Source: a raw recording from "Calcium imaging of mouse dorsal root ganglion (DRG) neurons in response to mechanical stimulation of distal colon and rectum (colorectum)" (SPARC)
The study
The authors remove the mouse colorectum with its spinal nerves and DRGs, keep them alive in warm Krebs solution, and stimulate the colorectum mechanically (distension, mucosal shear) and then chemically, to find which DRG neurons respond and where they lie.

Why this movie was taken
It is one of many recordings collected across ganglia, mice and stimuli, not selected for its content. It shows the L6 DRG of mouse 20200108 (male, 14.5 weeks, saline group), still connected to the colorectum. VGLUT2 sensory neurons express GCaMP6f (brighter when calcium rises); only a small share of a ganglion's neurons serve the colon. From the file name, the stimulus is probably graded distension (15 to 60 mmHg); onset times are not recorded. Widefield; 172 frames over 0 to 39.9 s (about 0.23 s apart), one in 14 of 2400 kept, so brief events can be missed. Top: fluorescence, reduced in size. Bottom: same field, aligned, each spot's rise over baseline relative to its surroundings (black none, white 5%), lightly smoothed; whole-field changes are hidden, and movement, focus shifts or debris can light it up. Scale not recorded.

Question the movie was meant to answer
Do any neurons in this ganglion change their calcium signal during the recording, and if so which, when and for how long?

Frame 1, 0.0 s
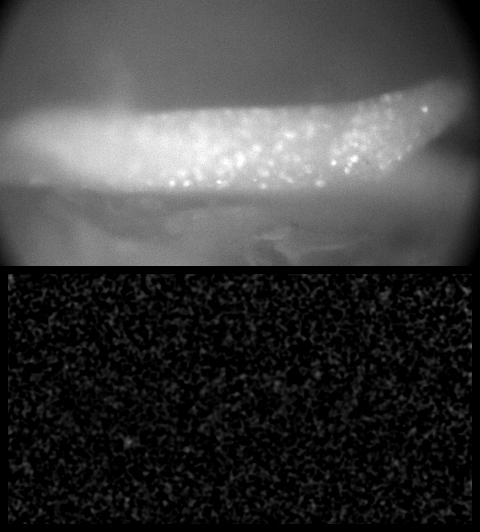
The L6 dorsal root ganglion houses the cell bodies of sensory neurons, each sending one axon branch to the periphery and another toward the spinal cord. Here some peripheral branches still reach the colorectum, where stretch opens mechanosensitive channels in the endings and triggers spikes. In DRG neurons generally, spikes that invade the soma open voltage-gated calcium channels, and GCaMP6f reports the calcium entering, rising quickly and decaying over a fraction of a second or longer. The probable graded distension therefore asks which few somata belong to colon afferents, and whether they fire briefly or throughout the stretch.

At this moment the ganglion looks quiet. Dozens of round somata stand out along its lower margin and toward one tapered end, while the opposite end is a diffuse glow, probably axon bundles or neurons below focus, so cells there could respond unseen. The brightest somata are not necessarily active: steady brightness can reflect more indicator, higher resting calcium or a shallower position. The rise-over-baseline map supports rest, showing only fine noise across tissue and background alike. One slightly stronger speck near the ganglion's lower margin, on the hazy side, is too faint to call a calcium response from a single frame.

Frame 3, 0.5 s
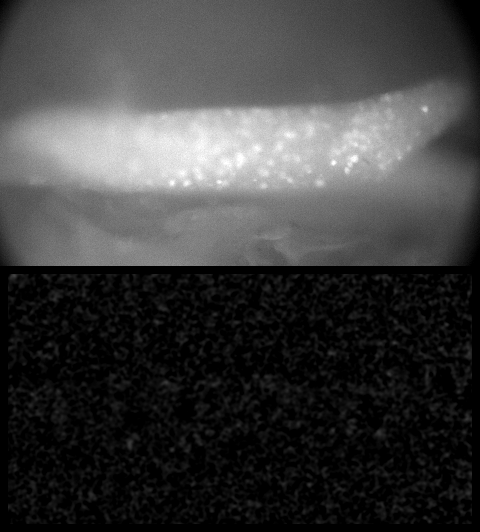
The ganglion stays close to rest through this first half second. The bright somata stay flat, and the rise-over-baseline map shows mostly faint grain that rearranges from frame to frame, inside and outside the tissue. One spot near the upper margin of the tapered end sits just above that grain, at about 1%, at both 0.2 and 0.5 s, and could be a neuron firing a little. Any other colon afferents here are silent or firing too little to lift somatic calcium visibly, which would fit a colorectum not yet stretched, though the onset of distension is unknown.

The speck near the lower margin on the hazy side deserves a revision: it holds the same place across three successive samples, dimming from about 1.5 to 1%, so random noise is unlikely. It looks like the tail of a small calcium rise in a neuron below focus. No distinct cell body is visible there, but in a recording of this same ganglion during mucosal shear a source at this place rises and falls repeatedly, which favours a real neuron over tissue movement. With no known stimulus yet, its firing may be spontaneous.

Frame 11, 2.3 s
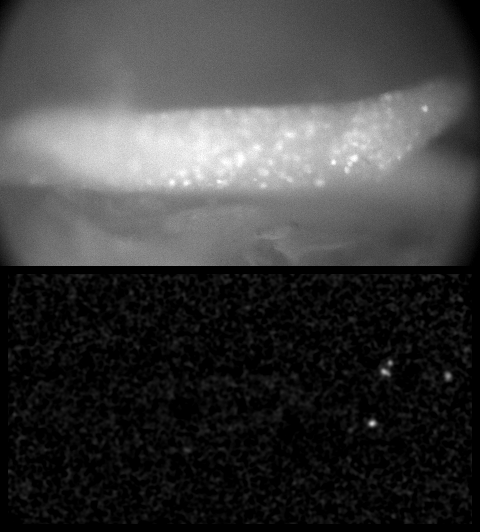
A small group of neurons begins responding almost together: three or four soma-sized spots in the tapered end of the ganglion rise between 1.6 and 2.1 s and strengthen by 2.3 s. Two touch near the upper margin, perhaps neighbouring cells; one lies near the tip and the strongest beside the cluster of bright somata. Each gains only a few percent, while those bright somata stay flat, so resting brightness does not predict activity. Tissue movement would more likely light up many cell edges.

The shared onset suggests a common drive, probably the start of distension opening stretch-sensitive channels in several colon endings, with spikes then loading the somata with calcium. Spontaneous coincidence is less likely. The lower member of the touching pair had already shown a small rise, to about 1.7% at 1.2 s, probably from a few spikes before the shared onset; its new signal begins slightly to one side of that spot and is elongated by 2.3 s, so it may hold two somata. One bright soma on the lower margin is raised very faintly and stays a candidate. The hazy-side speck faded smoothly over about a second and a half, as calcium clearing from a neuron would.

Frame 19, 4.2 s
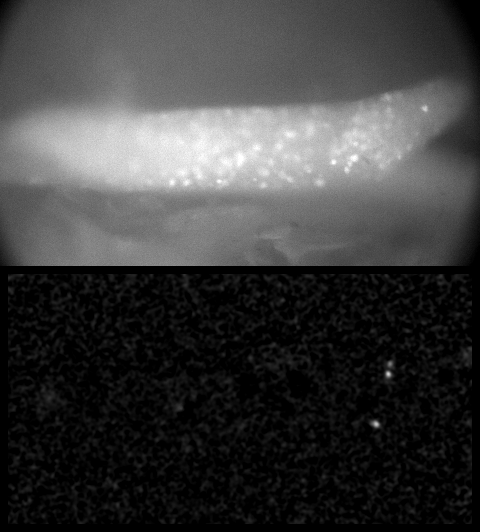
The neurons that began together are now parting ways. The cell near the tip falls from 2.3 s and merges into the noise by 3.0 s, so its calcium rise lasted about a second, as expected from a short burst of spikes that stops while pumps and buffers clear the calcium. The touching pair stays raised throughout, which suggests repeated firing or slow clearance. Rapid and slow adaptation to the same stretch would explain the difference, though the stimulus timing remains unknown.

Beside the bright cluster, the strongest signal weakens and broadens around 3.0 to 3.3 s, then strengthens again slightly nearer the tip. One neuron is probably decaying while its neighbour activates; the lower member of the pair shifts similarly. The upper member holds its place, arguing against whole-tissue drift, but local movement or refocusing remains possible. The responders may therefore number more than four. The faint lower-margin candidate has faded, and most somata remain flat.

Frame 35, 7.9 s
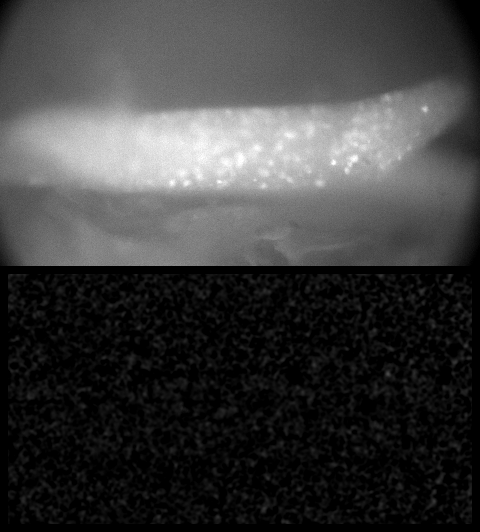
The sustained responders keep firing for about two more seconds and then stop nearly together. The touching pair and the cell beside the bright cluster hold a plateau until about 6.5 s and begin falling by 6.8 s. The cluster cell and the pair's upper member are faint by 7.2 s and almost gone by 7.9 s; the pair's lower member, the most strongly loaded at about 4%, falls more slowly and still holds 1% at 7.9 s. Because calcium in most of these cells falls within about a second once the drive ends, the long plateau probably reflects continued spiking rather than the slow clearance I had allowed for.

A rise of about five seconds with a shared end fits a stretch held and then released, driving slowly adapting afferents; earlier work on this kind of preparation used pressure steps of five seconds each (PMC6513768). A weaker neighbour of the pair, toward the tip, is raised from about 4.4 s, peaks near 5.6 s at about 2% and declines slightly ahead of the others, perhaps a cell recruited late or driven weakly. An even fainter cell beyond it, toward the tip, reaches about 1% over the same period. A soft spot on the hazy side is raised weakly through much of this plateau and may be an out-of-focus neuron. Most somata stay flat.

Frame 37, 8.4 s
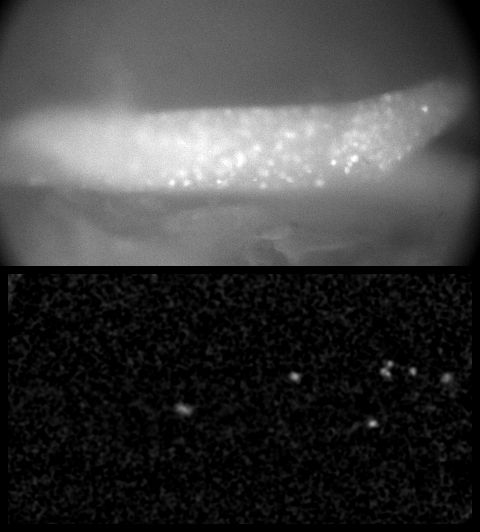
A second wave of activity sweeps through the ganglion about six seconds after the first began. The touching pair's lower member, a cell between the pair and the tip, the cell beside the bright cluster and a soft spot on the hazy side rise faintly by 8.2 s. By 8.4 s these are stronger, and the pair's upper member, a cell near the tip and one near the upper margin midway along the ganglion have joined.

Most sites seem to be earlier responders reloading with calcium, but the mid-ganglion cell was not noted before. A renewed, perhaps larger stretch could drive the known afferents and recruit higher-threshold ones; a spontaneous colon contraction could do the same. The 0.2 s lag may reflect different thresholds or simply slower rises. A faint streak beyond the ganglion hints at slight movement, yet compact spots amid flat somata favour calcium. The hazy-side spot now looks more like a deep, defocused neuron.

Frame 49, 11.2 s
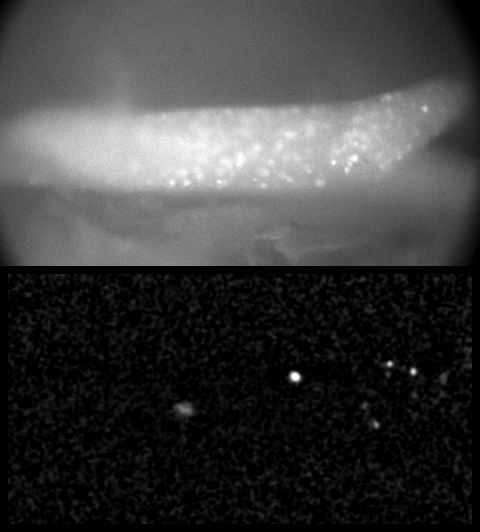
The second drive is sorting the responding neurons by how long they keep firing. The newly recruited mid-ganglion cell passes the 5% ceiling of the map by 8.9 s and stays there through 11.2 s, as expected of a higher-threshold, slowly adapting afferent. The tip cell reaches the ceiling at 8.9 to 9.6 s, then falls to half by about 10.7 s and is nearly gone by 11.2 s. Its signal is centred slightly farther from the tip than the first-wave tip signal, while the pair's upper member has not moved, so a stronger neighbour has probably been recruited rather than the same cell repeating its early drop-out.

The pair's lower member also fades, while its upper member persists. The cell between pair and tip, barely raised in the first wave, is now strong and steady at about 4%; the weak neighbour closer to the pair rises only slightly. Stronger recruitment favours a larger stretch, though a colon contraction remains possible. Beside the bright cluster, the signal again begins on one side and shifts tipward, supporting two neighbours, one responding early and the other lasting longer. The hazy-side spot stays raised. Faint spots below the between cell from 9.6 s and near the cluster from about 10.5 s are only candidates.

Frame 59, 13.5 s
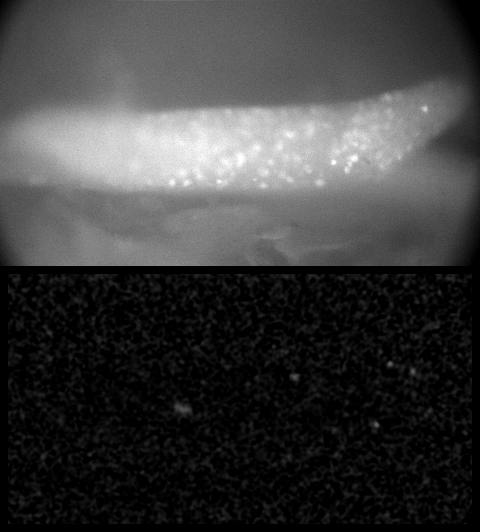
The second wave ends the way the first did: neurons that held their calcium up fall together after 13.1 s. By 13.5 s the pair's upper member, the cell between pair and tip, and the cell beside the bright cluster are faint. Both waves last about five seconds and begin about six seconds apart, which fits timed distension steps better than irregular spontaneous activity, although rhythmic colon contractions could also do this.

The mid-ganglion cell behaves differently, dimming from about 11.9 s and much weaker by 12.8 s while its companions hold. Its firing probably adapts during the stretch, so my "slowly adapting" label was too simple; the map's 5% ceiling may also have hidden an earlier decline. The candidates below the between cell and near the cluster persist for over a second before fading with the others, so they are probably weak, late-recruited neurons. The hazy-side spot also dims but remains visible, perhaps because calcium clears more slowly there.

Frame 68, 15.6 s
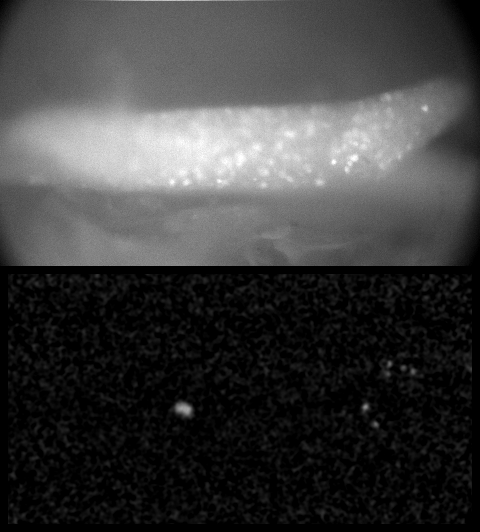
A third wave begins between 14.5 and 14.9 s, after the tapered-end neurons had been silent for about half a second. It comes roughly six and a half seconds after the second wave, and this regularity strengthens the case for timed distensions, though rhythmic contractions still fit. The hazy-side source rises abruptly from its leftover glow and is now the strongest responder, so a deep, defocused neuron, or several overlapping ones, is probably being driven harder. The cell between pair and tip peaks early at about 15.2 s and then dips, while the touching pair and the cell beside the bright cluster reload more gradually, the pair's lower member only from about 15.4 s. A second cell near the cluster and a weak spot next to the between cell also appear.

The mid-ganglion cell, so strong last time, brightens only slightly, to just over 1% at 14.2 to 14.5 s, before most of the others, and is lost by 15.4 s. Its failure to join so far weakens my higher-threshold explanation, since a similar or larger stretch should have reached it. It may be desensitised, or a different local stimulus may have driven it. Faint signal at the ganglion's edge suggests slight movement, but such cell-specific changes favour calcium.

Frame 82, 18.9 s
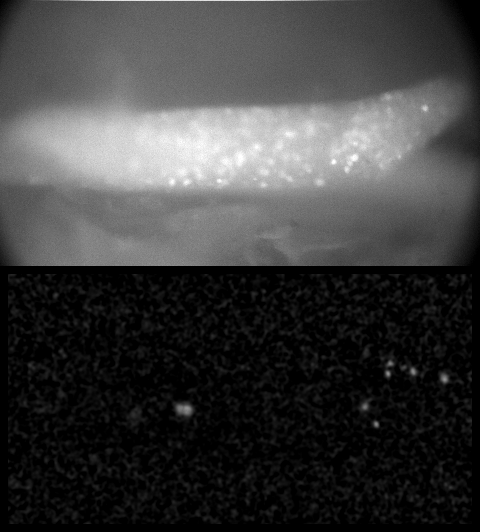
The third wave is still driving the colon-responsive neurons about four seconds after it began, but individual cells join and leave within it. The hazy-side source, the touching pair, the cell between pair and tip, and the two cells beside the bright cluster all stay raised, consistent with continued spiking.

The mid-ganglion neuron, at the same position as before, joins late: it is raised from 16.3 to 17.5 s, reaching just over 2%, and is nearly gone by 17.7 s. It was therefore not silenced by desensitisation. Near the tip, the neuron that responded early and dropped out in the second wave is silent at this wave's onset, appears by 17.5 to 17.7 s and persists, reversing its earlier pattern.

One fixed threshold cannot easily explain these delays. Local colon contractions during a stretch, or pressure still climbing, might reach different endings at different times. The pair's lower member strengthens while its upper member dims at 16.6 to 17.3 s; the tissue shows no matching shift, so the two probably fire independently, although slight refocusing may contribute. A diffuse patch beside the hazy-side source, raised from about 17.7 s, remains only a candidate.

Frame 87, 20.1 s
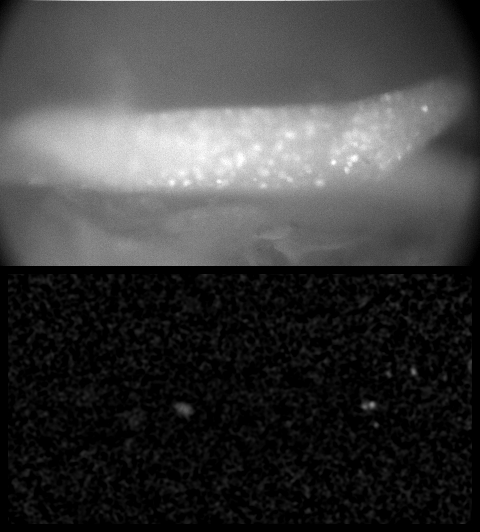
The third wave is ending after just over five seconds, about as long as the first two, so the shared drive on these colon afferents is probably being withdrawn. The neurons leave in sequence this time. The tip cell weakens from 19.1 s and is nearly gone by 19.8 s, then the touching pair fades, its upper member first. The cell between pair and tip and the lower cell near the bright cluster hold until 19.6 to 19.8 s and dim by 20.1 s. Falling pressure crossing each ending's threshold could produce this order, as could different calcium clearance.

One neuron goes against the trend: a tipward neighbour of the upper of the two cells beside the cluster appears at 19.4 s and is still rising at 20.1 s. The two are now visible side by side. They are not the source of the earlier tipward shifts, which came from the lower cell near the cluster, so these add another neuron to the local group. Its late firing may reflect a local contraction or an off-response, although it starts just before the others let go. The hazy-side source, two-lobed at 18.9 s, dims slowly and may contain two deep cells. Nearer the lower margin, a faint spot appears from 19.6 s.

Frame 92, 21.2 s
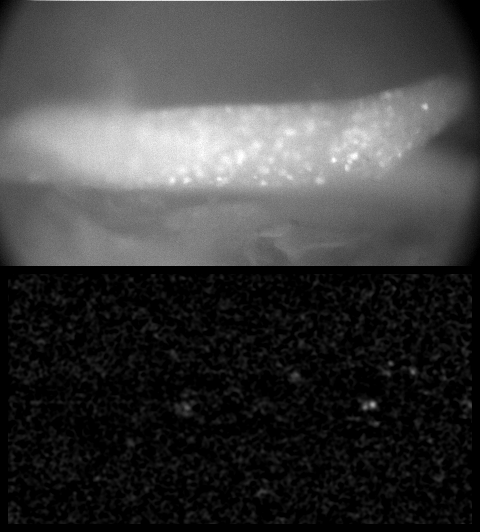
A fourth wave is just starting: after less than a second of quiet, the touching pair, the cell between pair and tip, and the mid-ganglion neuron rise together at 21.2 s. That is about six and a half seconds after the third onset. In two other distension recordings from this ganglion, similar waves also begin about six and a half seconds apart, and earlier work used five-second steps of 15, 30, 45 and 60 mmHg (PMC6513768), so timed pressure steps are now the likeliest drive. The ganglion makes a small, abrupt shift in this same sample, as if the filling colon tugs on it, so some of this first rise could be movement.

Before that, the between cell faded out by 20.8 s, but both cells beside the cluster stayed raised, the tipward one brighter and still climbing. Its activity outlasting the third wave suggests afterdischarge rather than slow clearance. The hazy-side source kept dimming slowly. The neuron nearer the lower margin on that side was raised from 19.6 s, peaked at 20.5 s and was still dimming at 21.2 s. It sits where the speck faded at the start, so it is probably the same deep neuron, firing spontaneously or as the stretch is released.

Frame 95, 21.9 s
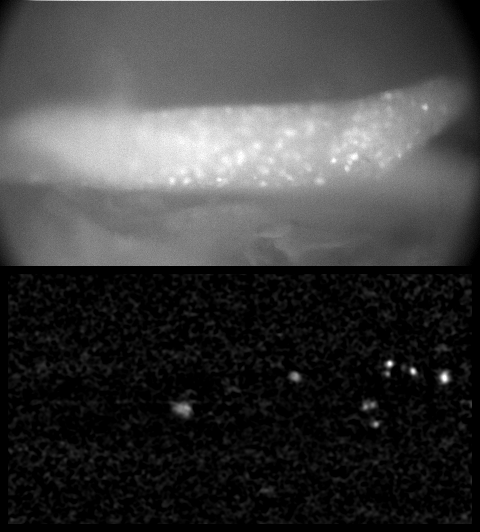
The fourth wave is now well established, and nearly every known responder is loading calcium at once. The tip cell is undetectable at 21.2 s, appears by 21.5 s and is the strongest responder by 21.9 s. The pair's upper member and the cell between pair and tip climb alongside it, and the lower cell near the cluster also strengthens. GCaMP6f generally responds to a brief burst in about a tenth of a second, so this climb over roughly half a second probably reflects calcium adding up during repeated spiking. The spots grow in fixed positions, which makes movement an unlikely cause of the 21.2 s onset.

The mid-ganglion cell joins from the start and levels off by 21.7 s, so its weak third-wave response was not lasting desensitisation. The hazy-side source reloads too. Only the tipward neighbour beside the cluster declines, as if its late third-wave activity is still ending, so its drive probably differs in timing. A faint spot beside the between cell remains a candidate.

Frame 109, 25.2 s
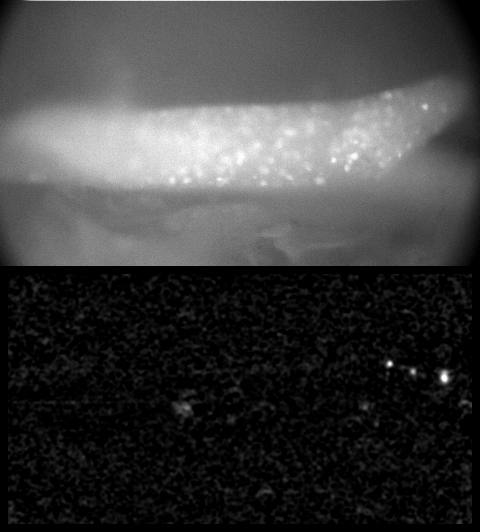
The fourth wave is still under way after four seconds, but several afferents are already adapting while others fire on. The mid-ganglion neuron peaks at 22.4 s, dims in steps and is gone by 24.7 s. It also faded about three and a half seconds into the second wave, so this decline is probably its own adaptation. The tip cell does the opposite of its second-wave behaviour, staying at the map's ceiling through 25.2 s at an unchanged position. Its duration is therefore not a fixed property; a larger or differently distributed stretch at its ending may set it.

Within the touching pair, the upper member dips at 23.1 s and recovers, while the lower fades from 23.6 s. The between cell holds, weakening slightly. Both side-by-side cells beside the cluster last to about 24.0 s before fading with the cell just below them, so the tipward one was not simply finishing its third-wave response, as I suggested. The hazy-side source dims gradually. Nearer the lower margin, the neuron seen between waves rises again briefly from 24.3 to 25.0 s, this time in mid-wave. The ganglion's small shift at 21.2 s is held throughout, as a sustained tug would do, so these cell-specific declines cannot come from movement.

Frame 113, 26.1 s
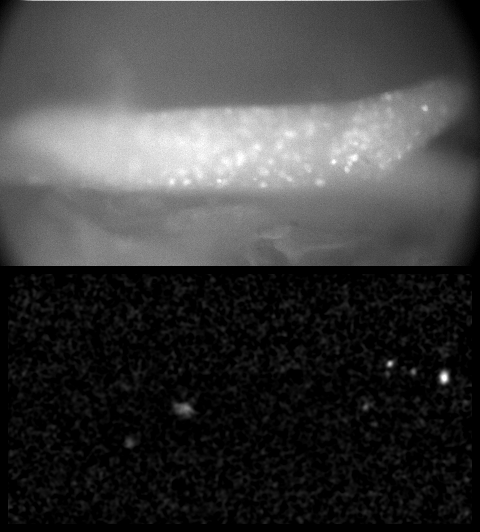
The fourth wave is nearing its end, and firing is becoming concentrated in one afferent. The tip cell holds at the map's ceiling through 26.1 s, almost five seconds after onset, so its ending is probably still strongly driven, although the ceiling could hide a slow decline. The pair's upper member weakens and the cell between pair and tip dims clearly by 26.1 s, while the cells beside the cluster remain weakly raised, consistent with falling drive or adaptation.

The hazy-side source no longer declines, and becomes slightly stronger and more compact from 25.9 s. Nearer the lower margin on that side, the deep neuron rises again from 25.7 s. This is its third episode since 19.6 s, and they fall at the end of one wave, in the middle of the next and near its close, so it follows neither the stretch nor its release. In a shear recording from this ganglion the same site also flickers repeatedly, which favours spontaneous or locally driven firing over an off-response. At 26.1 s the ganglion snaps back most of the way from the shift it made at 21.2 s, almost five seconds earlier, as expected when a five-second pressure step is released; this movement may contribute to the last changes.

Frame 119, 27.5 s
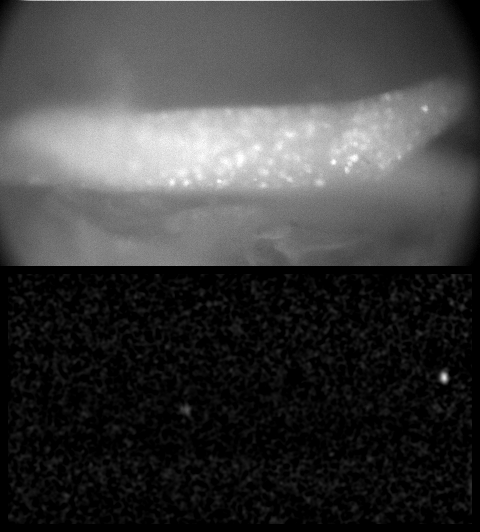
The fourth wave has ended, leaving one afferent's soma still loaded with calcium. The touching pair, the cell between pair and tip, and the last cell beside the cluster fade together from 26.4 s and are lost in noise by about 27.1 s, roughly five and a half seconds after onset. Such a shared exit, just after the ganglion springs back, again suggests withdrawal of a common drive.

The tip cell, by contrast, stays bright and only visibly dims from about 26.8 s, still holding about 4% at 27.5 s. After the second wave it lost half its signal within about a second of leaving the ceiling, so pumps and buffers alone should have cleared it faster; its slow fall probably includes spiking that continues after the stretch, although a larger hidden load is possible. The hazy-side source fades slowly too, as after earlier waves.

The source nearer the lower margin is down to a faint remnant by 27.1 s, so its activity again lasted about a second. No fifth onset is visible. Four waves are as many as the four pressures of a graded series would give, and none need follow.

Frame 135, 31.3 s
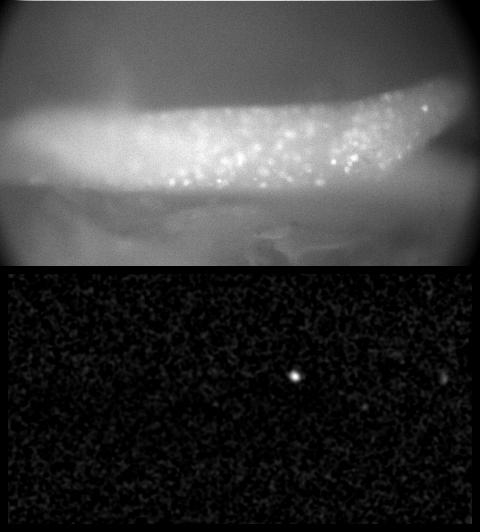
One afferent now fires almost alone, without the shared drive of the earlier waves. The mid-ganglion neuron near the upper margin begins rising by 28.2 s, about seven seconds after the fourth onset, climbs over roughly a second and stays near the map's ceiling from 29.2 to 31.3 s, so it is probably spiking repeatedly. A weak source beside the bright cluster also rises from about 28.0 s and persists at about 1%, but the touching pair and the cell between pair and tip stay silent.

The timing looks like a fifth beat, yet another whole-colon stretch should have driven those dependable responders, and the ganglion makes no shift here as it did with the fourth wave. The four pressures of a graded series have probably already been delivered, so this is more likely activity after distension: spontaneous firing, a delayed response to release, or a local wall movement at this neuron's ending. In another distension recording from this ganglion, a different responder, the pair's upper member, also fires strongly after the fourth wave.

The tip cell dims until about 29.2 s, then holds near 2% to 30.6 s and 1.5% to 31.3 s. Such an uneven tail favours weak continued firing over slow clearance. The hazy-side source has faded into noise.

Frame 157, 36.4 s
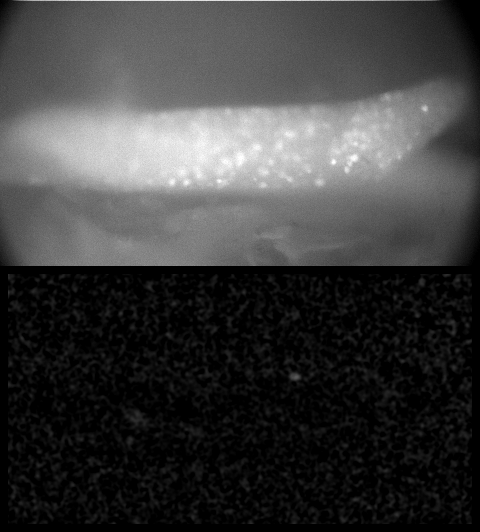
The mid-ganglion afferent's solitary discharge is running down, and no shared wave follows. The neuron stays strongly loaded through 32.7 s, then declines to about 1% at 36.2 s, with a brief rebound at 34.3 to 34.5 s and a first upturn at 36.4 s. After its fourth-wave peak it cleared within about two and a half seconds, so this slower, uneven fall probably reflects spiking that tapers off as the ending adapts or its local drive wanes. A larger calcium load could also lengthen it. The weak cell beside the cluster is nearly lost by 34.1 s and the tip cell's tail by about 35 s. The pair and the between cell stay silent.

The deep neuron nearer the lower margin now fires in a run of pulses: it rises at 32.2 s and peaks near 32.4, 33.6 and 35.2 s, the last reaching about 2%, then dims by 36.4 s. Repeated pulses without any shared wave argue against an off-response and favour spontaneous or locally driven firing. Above it, the diffuse patch first seen in the third wave returns at about 32.7 to 33.6 s and again from 36.2 s, so it is probably a neuron well below focus. The stronger hazy-side source farther along the ganglion stays silent.

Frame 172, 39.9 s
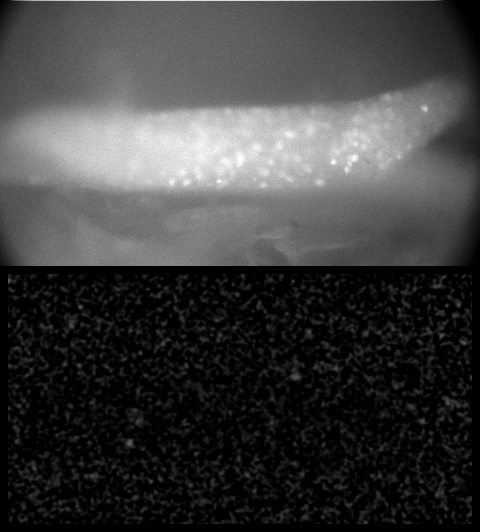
The mid-ganglion neuron fires once more, on its own timetable. It rises again from its trace between 36.4 and 36.9 s, almost nine seconds after its previous onset, holds near 3% to about 38.5 s, then dims to a faint remnant at 39.9 s. It stays well below its previous level, consistent with less spiking. The diffuse patch on the hazy side, just above the lower-margin neuron, is raised over the same period at under 1%, fading partly by 38.7 s; its rise began slightly earlier, so a shared drive is possible but unproven. The stronger hazy-side source that joined the distension waves stays silent.

The between cell and the cells by the cluster stay silent too, and the ganglion does not shift, so another distension step is unlikely. The pair's upper member shows a faint rise, just under 1%, from 39.2 s, too weak and too close to the end to call firmly. Continued spontaneous or locally driven firing fits best, though fatigue of the usual responders could contribute. A spot near the tip at 38.3 s is only a candidate.

The lower-margin neuron peaks at 37.1 s, is nearly lost by 38.5 s and peaks again at 39.4 s. Its pulses come about every two seconds here, alongside and apart from the mid-ganglion cell, so its firing is not an off-response. Stronger grain in the last frame makes the final fading less certain.

